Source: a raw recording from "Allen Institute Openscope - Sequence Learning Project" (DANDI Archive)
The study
Head-fixed mice on a running wheel passively watched three 2 s natural movie clips (A, B, C: greyscale footage of mice and their surroundings) during two-photon imaging of four visual cortical areas at two depths each. Random-order sessions came before and after training in the fixed order A-B-C. The study asks whether cortical neurons come to predict a learned sequence, and whether this is common to several areas.

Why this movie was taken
It is one excerpt of many, not chosen for its content, from a training session (repeats 252-262 of 500, 25 min in; two earlier training sessions). Awake female mouse 687158, 131 days old, Cux2-CreERT2;Camk2a-tTA;Ai93; lateromedial visual cortex (LM), 159 µm deep. GCaMP6f in upper-layer excitatory neurons brightens when a cell fires. Left: fluorescence. Right: same field as dF/F against each pixel's median in this clip, 0% black to +62% white; rises only, dim pixels damped. Flickering speckle is noise. It has 142 frames, about 0.42 s apart (four raw frames averaged), 0-59.32 s; pixels 1.21 µm. Clips run back to back: A starts at -1.2 s and every 6 s (4.8, 10.8 ... 58.8), B 2 s and C 4 s after each A. Recorded running speed is 0 throughout. Motion-corrected, cropped, smoothed; single plane.

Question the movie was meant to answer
Which cells brighten, when, and does any activity follow particular clips or the repeating sequence?

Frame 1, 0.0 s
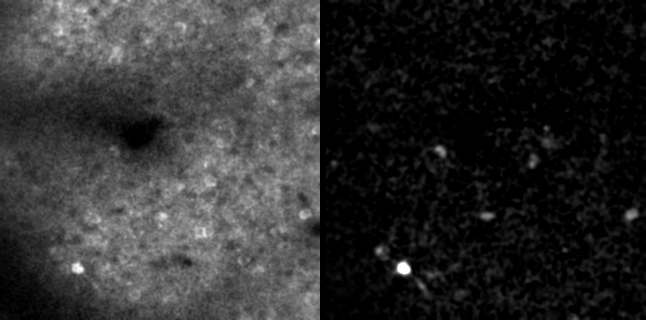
Layer 2/3 pyramidal neurons of LM, a higher visual area that receives strong input from primary visual cortex, fill this plane, and they carry information about what the mouse sees as sparse spiking. Each burst of spikes lets calcium in through voltage-gated channels, and GCaMP6f binds it and brightens within about 100 ms, then fades over several hundred ms, so one frame sums up the recent firing. Many somata appear as rings because the sensor is largely kept out of the nucleus; between them lies a haze of labelled dendrites and axons, and the dark gaps are probably blood vessels, which hold no sensor and shadow what lies beneath. The experiment asks whether these cells follow the content of a clip, or come to anticipate the next one in the trained A-B-C order.

At 1.2 s into clip A, with the mouse stationary, the population is mostly quiet. One neuron near the dim lower-left edge is strongly active, above the 62% ceiling, and a thin streak beside it is probably its dendrite sharing the calcium rise. A handful of other cells are weakly raised, perhaps from ending or smaller bursts. A single frame cannot tell whether clip A drove any of this; the repeats every 6 s will test it.

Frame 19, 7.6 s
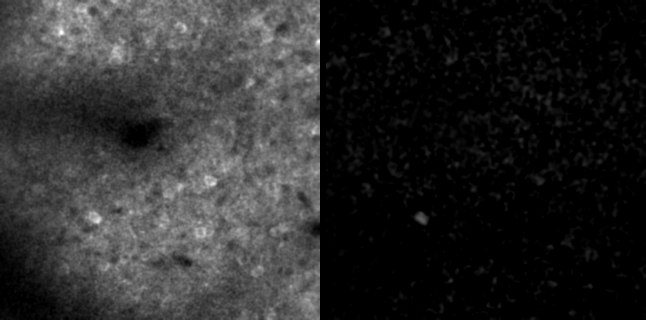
Different small sets of neurons fire at different moments, so LM is coding this footage sparsely, with activity moving from cell to cell rather than rising everywhere. Early in clip B (1.3 s) two lower cells fire strongly; the one nearer the right edge has largely faded by 2.5 s, as expected of GCaMP6f once a burst ends. The largest group fires as B gives way to C. A neuron just right of centre, with its radiating dendrites, and a ring-shaped soma left of the lower vessel shadow are already strong at 2.5 s, 0.3 s before C; an upper-left and an upper-right neuron follow at 2.9-3.4 s. The central neuron nearly fades by 3.8 s but fires again at 4.6 and 6.7 s, near the ends of C and A, so it is not tied to one moment. A left-edge neuron fires late in C (4.2 s). A cell at the top edge is bright as clip A restarts, too close to the transition to assign to either clip.

During A one lower-left neuron fires at 5.5-5.9 s, joined from 5.9 s by the neighbour that was strong at 0.0 s. This hints at a clip-A response, but two occasions could be chance. The strong early-B cells are not evident at 7.2-7.6 s: their firing may be unreliable.

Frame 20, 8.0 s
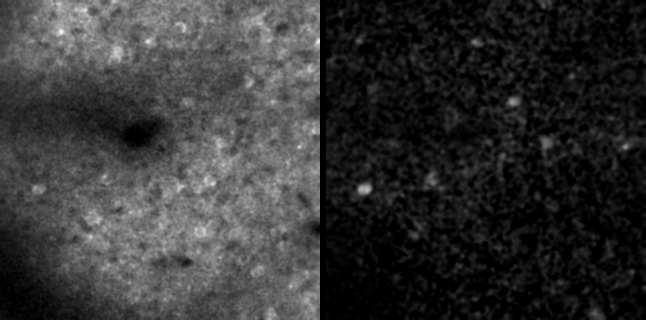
A few neurons brighten against a glow that spreads through the whole plane, so this frame is weak evidence about which cells fired. Within one 0.42 s step, mean fluorescence rises about 5% and several scattered somata stand out, strongest near the left edge (about 40%) and above centre (about 30%). The glow is roughly proportional in bright and dim tissue, and the somata and vessel shadows keep their positions and outlines, so movement of the brain is unlikely to explain it. Shared calcium activity in the mesh of dendrites and axons is the likeliest source: in primary visual cortex such neuropil fluctuations stay coherent over at least 200 µm (PMC5519560). A small change in collected light could look the same. Either would lift faint somata slightly, but the two strongest far exceed the glow and probably fired.

The lower-left-of-centre soma that was moderately raised at 7.6 s also dims, as GCaMP6f does after a brief burst. This is 1.2 s into B. The matching moment of the previous B, 2.0 s, was also nearly quiet, so no clip-B response repeats here.

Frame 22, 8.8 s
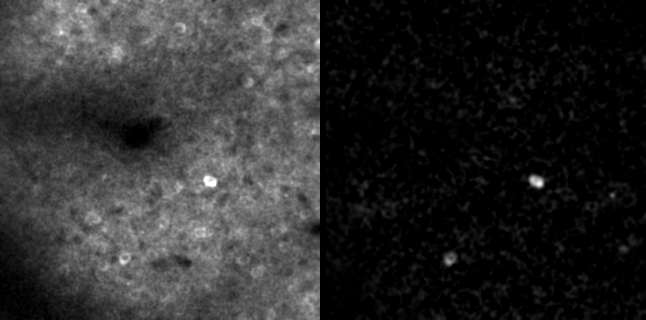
Two neurons fire as clip B ends. The soma just right of centre starts to brighten at 8.4 s (1.6 s into B) and is near the display ceiling by 8.8 s, so its burst probably continued across both frames. The ring-shaped soma left of the lower vessel shadow rises with it, more modestly. A lower-right cell, prominent only at 8.4 s, has nearly faded, so it fired briefly.

The scattered somata of 8.0 s mostly disappear as the plane-wide glow subsides. The vessel shadows keep their outlines throughout, so the central signal reports spikes rather than tissue movement.

The same two neurons fired together from 2.5 s, 1.7 s into the previous B. This second match makes them candidates for sequence-locked activity: they may follow late-B content or anticipate C, which is only starting at 8.8 s. The upper-left and upper-right neurons that followed them last time are not evident yet.

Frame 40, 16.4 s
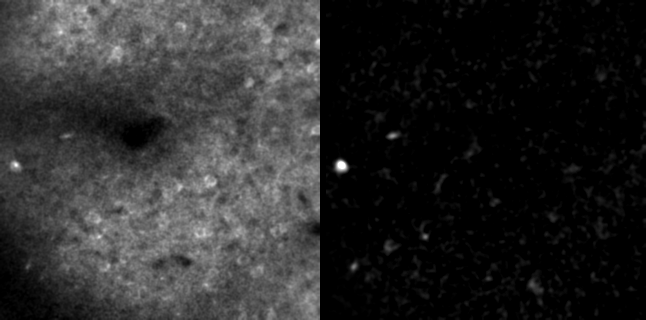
The same LM neurons fire around the B-to-C transition for a third cycle, the best evidence so far for activity locked to the sequence. The soma just right of centre, the ring-shaped soma left of the lower vessel shadow and a lower-right neuron are quiet at 13.9 s and all above the ceiling at 14.7 s, 0.1 s before C. As they begin to fade at 15.1 s, the upper-left and upper-right neurons saturate, so the response passes between sets as it did from 2.5 to 3.4 s. Late-B content could drive the first set, or they could anticipate C. A frame averages 0.42 s, so this one may include C's start, but the central rises at 2.5 and 8.4 s came too early for that. The lower-right and upper neurons were absent around 8.8 s, so participation varies between repeats. The vessel shadows hold their shape, favouring spikes over displacement.

Earlier, the top-edge neuron is bright at 10.9-11.4 s as A restarts, its second match. The lower-left neuron follows at 11.8 s and its neighbour at 12.2 s, repeating their order at 5.5-6.3 s. The field is then silent until 13.9 s. By 16.4 s the transition cells have faded and the left-edge neuron is firing late in C, as at 4.2 s.

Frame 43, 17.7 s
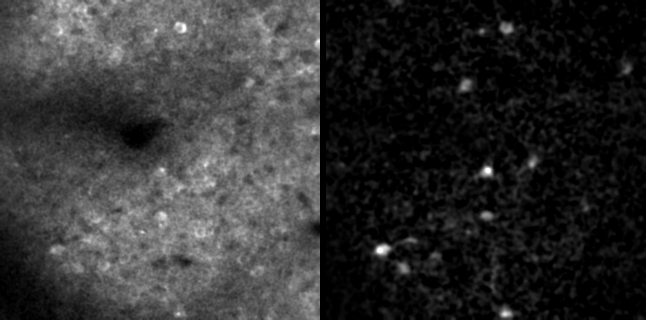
Clip A restarts at 16.8 s, and a top-edge neuron fires with it: bright at 16.8 and 17.2 s, it has faded by 17.7 s. It occupies the position of the cell seen near A's two earlier restarts, so it has responded around all three C-to-A transitions so far. That makes it a good candidate for sequence-locked activity, though late-C content, A's onset and anticipation of A remain possible drivers.

At 17.7 s, 0.9 s into A, a different group becomes active within one step, most strongly a lower-left neuron and a soma below the main vessel shadow. A thin process extends from the lower-left neuron, probably a dendrite sharing its calcium rise. It is the cell that fired at 5.5-5.9 and 11.8 s, 0.7-1.1 s into earlier A clips, strengthening the clip-A reading; its neighbour, strong at 0.0 s, is moderately raised. Mean fluorescence rises about 5% with outlines unchanged, so neuropil activity may lift some of the weaker somata slightly.

The left-edge neuron nearly fades by 16.8 s, consistent with a brief burst.

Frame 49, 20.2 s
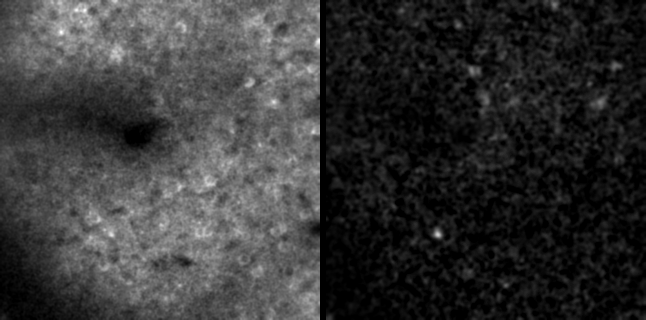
LM's activity passes to a neighbour of the lower-left neuron late in clip A. Moderately raised at 17.7 s, this cell exceeds the display ceiling at 18.1 s with a thin process alongside, probably its dendrite, and stays strong at 18.5 s (1.7 s into A), so it probably fired a sustained burst. The two cells fired in the same order at 5.5-6.3 and 11.8-12.2 s, and at 0.0 s this neighbour was saturated while the first was only moderately raised. Clip A therefore seems to recruit a short succession rather than one cell.

As B begins at 18.8 s, the soma fades and a branched process lights up beside it without an obvious soma, probably dendrites of another neuron lying out of plane. The soma below the main vessel shadow, nearly gone at 18.1 s, brightens again at 18.9 s, probably as a second brief burst, since GCaMP6f can lose most of its signal within one 0.42 s step.

B then finds the population mostly quiet; one lower neuron rises from 19.8 to 20.2 s. The strong early-B pair of 1.3 s does not clearly recur at 19.4 s, weakening any clip-B lock.

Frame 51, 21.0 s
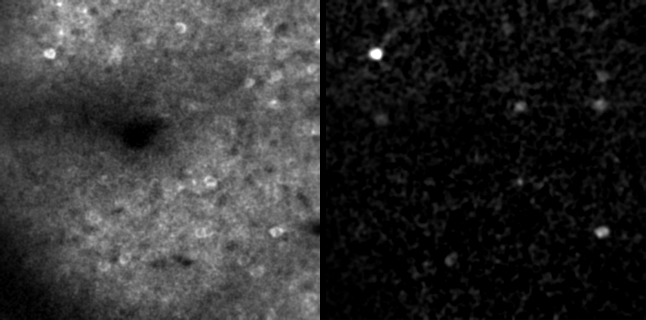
The B-to-C transition again recruits several LM neurons, the fourth cycle in a row. The soma just right of centre fires at 20.6 s, 0.2 s before C starts, making C's onset an unlikely trigger; late-B content or anticipation remain possible, and the fixed order still cannot separate them. The ring-shaped soma left of the lower vessel shadow rises only weakly, so its participation is less reliable. A lower-right cell starts at 20.6 s and strengthens at 21.0 s; it is the one active around this transition at 14.7-15.1 s.

Two upper-right somata are also raised across the boundary. At 21.0 s the upper-left neuron jumps above the ceiling within one step, 0.2 s into C. It also followed the central soma at 2.9-3.4 and 15.1 s, so the handover has now appeared in three of four cycles; late-B drive and C's onset both remain possible.

The central soma has almost vanished by 21.0 s, implying a brief burst. The vessel shadows hold their outlines, so the loss is best read as sensor decay.

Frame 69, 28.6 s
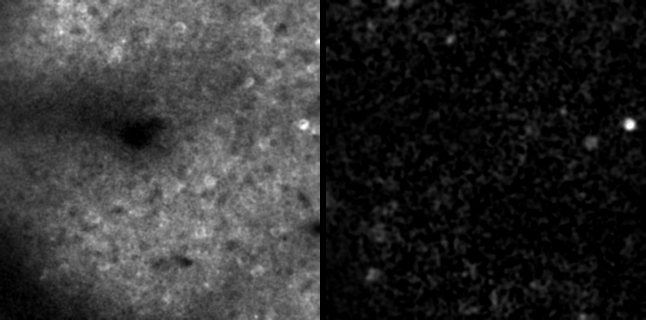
The B-to-C response returns for a fifth cycle, again led by the soma just right of centre. It is strongly raised at 26.5 s, 0.3 s before C, too early for C's onset to be the cause. By 26.9 s it and the lower-right neuron are above the ceiling and the ring-shaped soma is bright; by 27.3 s only modest, fading signals remain. The upper-left and upper-right neurons do not follow this time.

The preceding C-to-A passage also repeats. The left-edge neuron fires at 22.3 s, 1.5 s into C, its third match, together with a top neuron. The top-edge neuron then fires at 22.7-23.1 s, around A's restart for the fourth time. In A the first lower-left neuron is strong at 23.6 s, with its thin process, and its neighbour takes over at 24.0-24.4 s, the same order as before. That repetition makes chance an unlikely explanation for the clip-A pair.

The field is silent from 24.8 to 26.1 s. The latter exactly matches 2.1 s, when the early-B burst of 1.3 s had already passed, but 25.2 s is quiet too, further weakening any lock to early B. At 28.6 s a right-edge neuron fires late in C instead of the left-edge one.

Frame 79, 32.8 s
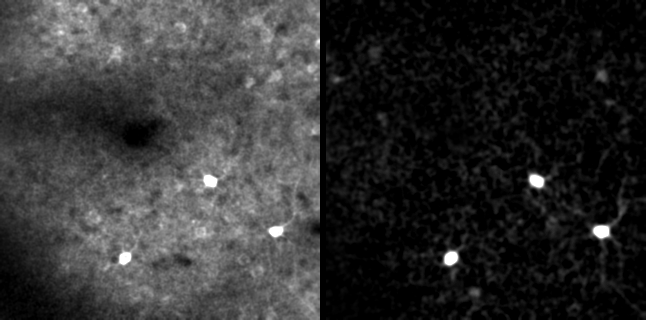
The same three LM neurons fire together as B gives way to C, a sixth cycle in a row with activity at this transition and one of the strongest. The soma just right of centre, the lower-right cell and the ring-shaped soma left of the lower vessel shadow are all quiet at 32.0 s, 1.2 s into B, and above the ceiling at 32.8 s, just as C begins. Fine dendrites of the lower-right cell light up too, so these are probably large bursts. With the vessel shadows unchanged, displacement cannot explain them. This frame may average C's first moments, so alone it cannot exclude C's onset, but the central soma rose before C in earlier cycles. Late-B content fits simply, while anticipation of C remains possible. Strength varies between repeats, perhaps with internal state.

Earlier, the top-edge neuron fires at 29.0 s, just after A restarts, for the fifth time. The lower-left pair follows: the first is moderately raised at 29.9 s, while its neighbour saturates then and stays saturated at 30.3 s. A soma near the lower vessel shadow rises briefly with them. Early B again finds the field nearly silent.

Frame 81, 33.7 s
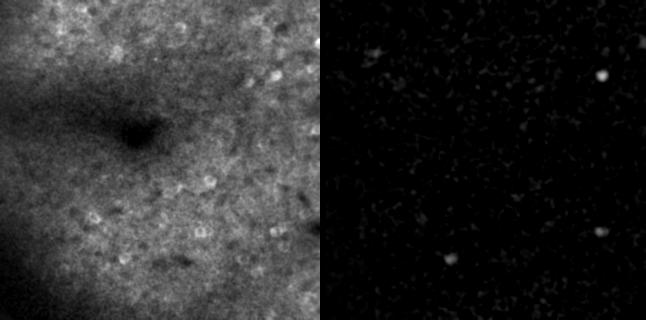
LM's response to the B-to-C transition passes from one set of neurons to another, so it unfolds over time rather than as one synchronous volley. As the first group subsides, an upper-left and an upper-right neuron exceed the ceiling at 33.2 s, 0.4 s into C. Fine dendrites radiate from the upper-right cell, suggesting a large burst. Both were at most weakly raised at 32.8 s, so most of their calcium rose after C began, late enough for C's onset to drive them. The upper-left cell is probably the one that fired 0.2 s into C at 21.0 s; late-B drive or anticipation also remains possible.

The central soma has almost faded by 33.2 s, while its two partners remain strong and fade to weak signals by 33.7 s. Its burst was therefore probably shorter, smaller or earlier. The upper-left cell also nearly vanishes by 33.7 s, whereas the upper-right stays moderately raised. The vessel shadows hold their shape, so firing rather than displacement probably explains this succession.

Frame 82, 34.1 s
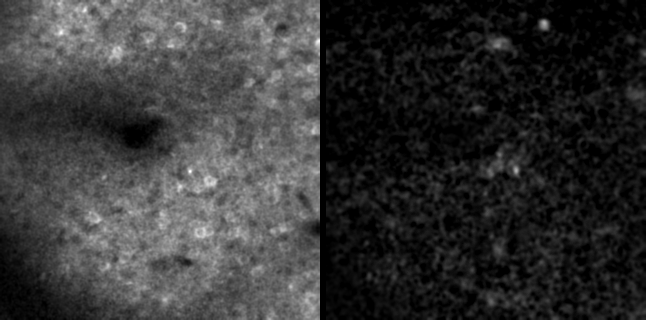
The transition response has ended and a diffuse glow takes its place, so the new signals at 34.1 s (1.3 s into C) are weak evidence of firing. Within one step mean fluorescence across the plane rises about 6%, in bright and dim tissue alike, and several unrelated spots appear together: two somata near the top and a loose cluster right of the main vessel. The vessel shadows and resting somata keep their positions and outlines, so movement is unlikely. Shared calcium in the dendrites and axons could produce the glow, as probably happened at 8.0 s, though a small change in collected light cannot be excluded.

The transition group fades as GCaMP6f decay predicts. The upper-right soma falls from about 40% to 10%, and the weaker lower-right and ring-shaped cells also decline, so their bursts had probably ended by 33.7 s.

The compact top soma, about 36% above its baseline, is the strongest new signal. It exceeds the general rise several-fold, so it probably includes real spikes.

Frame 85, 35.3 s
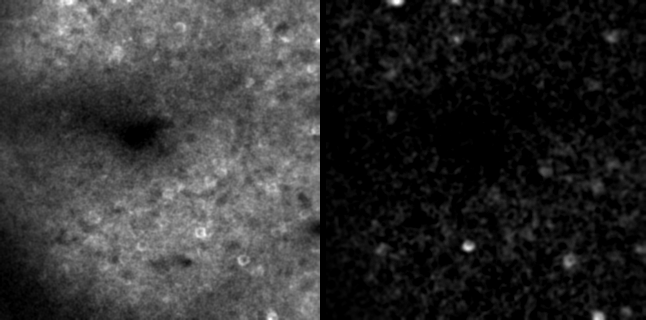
LM neurons fire around the C-to-A transition, with the clearest response at the top edge. That neuron is barely raised at 34.5 s, 0.3 s before A, exceeds the ceiling at 34.9 s and remains bright at 35.3 s. It is the earlier top-edge cell and has now fired around six C-to-A transitions in a row. Most of its rise falls at or just after A's restart, so A's onset, late-C content and anticipation of A all remain possible.

A soma in the lower field rises at 34.9 s and strengthens at 35.3 s, probably through continued firing. It lies about 25 µm from the ring-shaped B-to-C cell and is a different neuron, one that was also raised at 10.9-11.4 s as A restarted. A lower-left neuron starts at 34.5 s, peaks at 34.9 s and is gone by 35.3 s; it is separate from the clip-A pair.

The loose cluster of 34.1 s vanishes by 34.5 s and the compact top soma fades, consistent with brief activity and sensor decay. The vessel shadows hold their outlines, so newly raised lower-right and lower-edge somata at 35.3 s probably fired.

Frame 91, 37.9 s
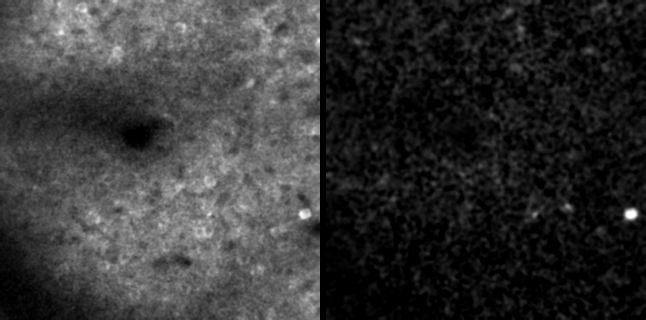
The lower-left LM neurons repeat their succession in a seventh consecutive A, strong support for a clip-A response. Two neighbours exceed the ceiling together at 35.8 s, 1.0 s into A. One fades by 36.2 s, while the other intensifies, stays bright at 36.6 s and is much weaker at 37.0 s, so it probably fired longer. At 37.4 s a branched process lights up nearby without a clear soma, resembling the one near B's start at 18.8 s, though 0.5 s later in the cycle.

Activity then passes to two right-side neurons. One is the lower-right cell of the B-to-C group, firing here at a different moment: it rises just before B, exceeds the ceiling with a thin process, probably its dendrite, at 37.0 s, stays strong at 37.4 s and fades by 37.9 s. It was also one of the early-B pair at 1.3 s, so it can respond to two parts of B, not always reliably. Its right-edge neighbour fires at 37.4 s, late enough for B's onset to drive it, and is still bright at 37.9 s. This is not the right-edge cell of 28.6 s, which lies about 110 µm away.

The top-edge cell has largely faded by 35.8 s.

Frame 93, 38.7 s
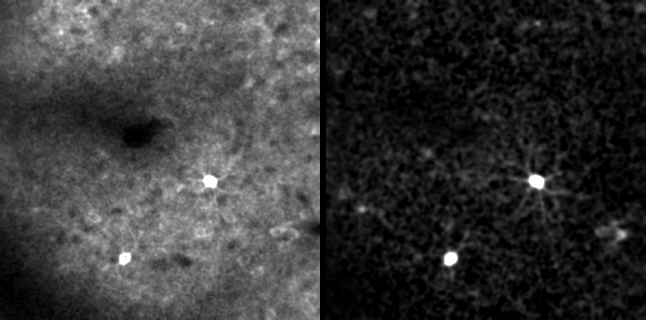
The two core B-to-C neurons fire again, the seventh cycle running with activity at this transition. The soma just right of centre and the ring-shaped soma left of the lower vessel shadow are both quiet at 38.3 s and above the ceiling at 38.7 s, about 0.1 s before C starts. Averaging over 0.42 s may take this frame past C's start, so the stronger evidence against C's onset is the earlier cycles in which the central soma led by 0.3 s or more. Late-B content or anticipation of C remains possible.

Dendrites light up all around the central soma, as in the first cycle at 2.5 s, so its burst was probably large, with calcium also entering through channels in those branches. The whole plane is a few per cent brighter than usual, which cannot produce signals this strong.

Two lower-right somata rise only moderately: the usual partner weakly, and a neighbour beside it more clearly. The right-edge neuron has largely faded by 38.3 s, as expected after a brief burst.

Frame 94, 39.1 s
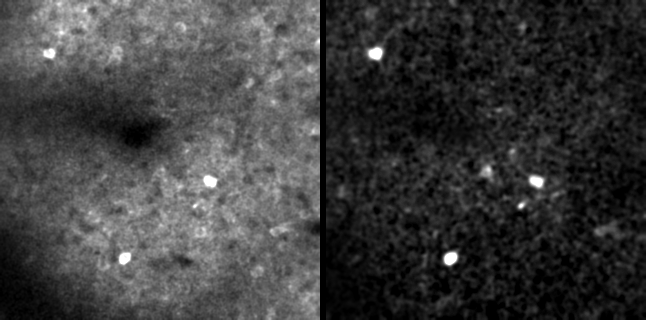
LM again hands its B-to-C response from the core pair to the upper-left neuron, repeating the order seen at 32.8-33.2 s. That neuron shows no rise at 38.7 s and is above the ceiling at 39.1 s, 0.3 s into C, with a faint process, perhaps a dendrite, leading from it. It followed the central soma in the same way at 2.9-3.4, 15.1, 21.0 and 33.2 s, so it is a good candidate for sequence locking, though it was absent around 8.8 and 27.3 s. Late-B content, C's onset or anticipation could each drive it. The upper-right cell rises only weakly this time.

The ring-shaped and central somata both remain above the ceiling, while the central cell's dendrites almost vanish. Thin branches clear calcium faster than the soma, which fits a burst that has just ended. The plane is at its brightest here, about 7% above its usual level, with vessel outlines unchanged; neuropil activity may contribute. Of the small new signals, the soma below the main vessel shadow rises about 47% and a compact spot beside the central soma about 50%, too much for the glow alone. The lower-right somata stay weak.

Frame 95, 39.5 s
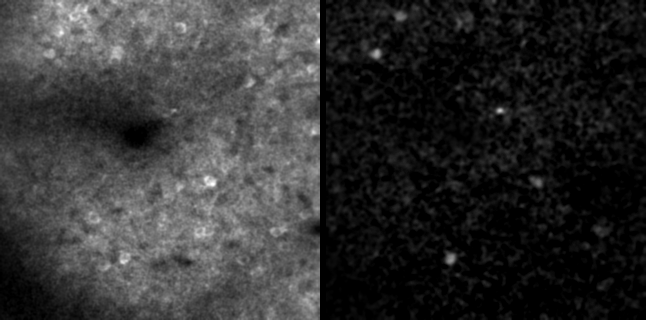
LM's B-to-C response is ending: by 39.5 s, 0.7 s into C, no soma remains above the ceiling, and no comparably strong group has replaced it. The upper-left neuron drops from saturation to a moderate signal in one step, so its burst was probably confined to the first few hundred milliseconds of C, much as at 33.2-33.7 s. The ring-shaped soma is also moderate and the central soma weaker, the same order of fading as in the previous cycle, which suggests that the ring-shaped cell fires longer or more strongly. One lower-right soma is barely raised.

The small signals beside the central soma vanish together as the plane-wide glow subsides; the vessel shadows stay put, so brief calcium signals that decayed explain this better than movement. A tiny spot at the tip of the main vessel shadow brightens from a faint streak. It is too small for a soma, so perhaps it is a piece of dendrite. A top-left soma also rises weakly, to about 25%, and probably fired a little.

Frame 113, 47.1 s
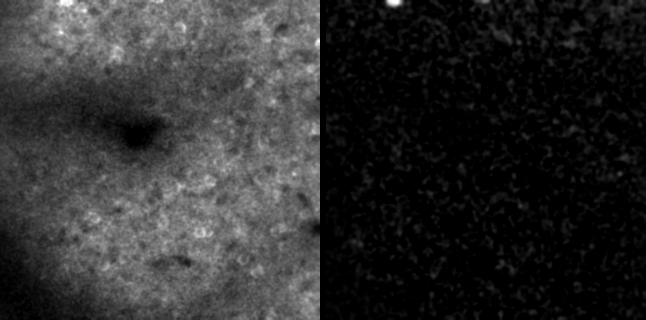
The B-to-C sequence returns for an eighth cycle. The soma just right of centre is strong at 44.6 s, 0.2 s before C, with a thin process lit beside it, probably its dendrite. This timing again favours late-B content or anticipation over C's onset. The ring-shaped and lower-right partners join only weakly at 45.0 s, so the central neuron is the most dependable member. The upper-left neuron saturates at 45.0-45.4 s, 0.2-0.6 s into C, and the upper-right neuron reaches the ceiling at 45.4 s, repeating the handover; both are fading by 45.9 s. A second top-left neuron fires with them at 45.0 s.

In the preceding A, the first lower-left neuron peaks at 41.7 s and its neighbour follows at 42.1 s, again in their usual order. The top-edge neuron is only moderate as A starts at 40.8 s, but next time it is already raised at 46.7 s, 0.1 s before A, and saturated at 47.1 s, so this C-to-A response recurs with variable strength. A different top-edge cell is active during A (41.2-41.7 s) and again early in B (42.9 s), so it does not clearly prefer one clip.

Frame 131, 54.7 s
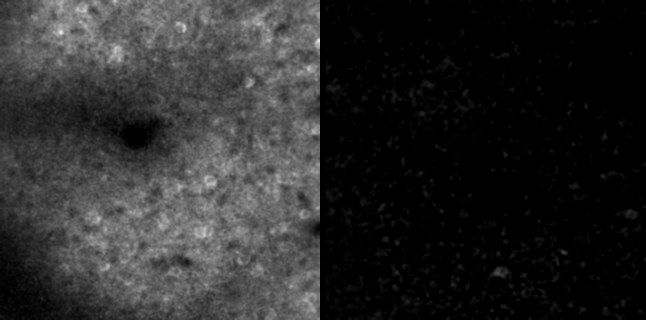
LM repeats its sequence-linked pattern over one more cycle. The soma just right of centre starts to rise at 50.5 s, 0.3 s before C, and is above the ceiling at its brightest point at 50.9 s, with the ring-shaped soma left of the lower vessel shadow weakly raised, giving a ninth cycle with activity at this transition. A rise this early argues again for late-B content or anticipation of C over C's onset. The upper-right neuron follows strongly at 51.3 s, 0.5 s into C, while its upper-left counterpart is barely raised: the handover recurs, but with a different partner missing.

In A, the first lower-left neuron is active at 47.5-48.0 s and its neighbour saturates at 48.4 s, the usual order. In the next A, the top-edge neuron is saturated at 53.0 s, 0.2 s after the restart, and fading by 53.4 s. The first lower-left neuron then rises to about 50% at 53.9 s, but its neighbour barely responds, so participation varies. By 54.7 s, just before B, the field is nearly silent.

The right-edge neuron is moderately active at 49.6 s, 0.8 s into B, close to its timing at 37.4 s. The left-edge neuron is weakly raised at 52.2 s, 1.4 s into C, its fourth match.

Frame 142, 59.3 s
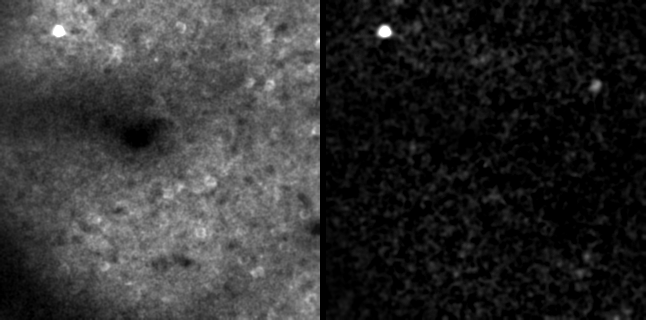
LM replays its B-to-C pattern for a tenth consecutive cycle. The field is quiet at 56.4 s, late in B. At 56.8 s, as C begins, the soma just right of centre and the ring-shaped soma saturate, with dendrites lit around the central one and the lower-right cell moderately raised. At 57.2 s, 0.4 s into C, the upper-left and upper-right neurons join while the first pair is already declining, and fine dendrites light up beside the upper-right cell, as at 33.2 s. By 57.6 s the first pair has nearly faded and only weak upper signals remain: the same handover. In this cycle alone, late-B drive, C's onset and anticipation cannot be separated.

The population is silent again at 58.5 s. The top-edge neuron fires at 58.9 s with A's restart, a tenth match in ten transitions. At 59.3 s, 0.5 s into A, a top-left neuron that was moderately raised at 57.2 and 58.9 s saturates, so it fired strongly. A neighbour of the earlier upper-right cell rises modestly. The sequence-linked firing is reproducible; learned prediction is not established.

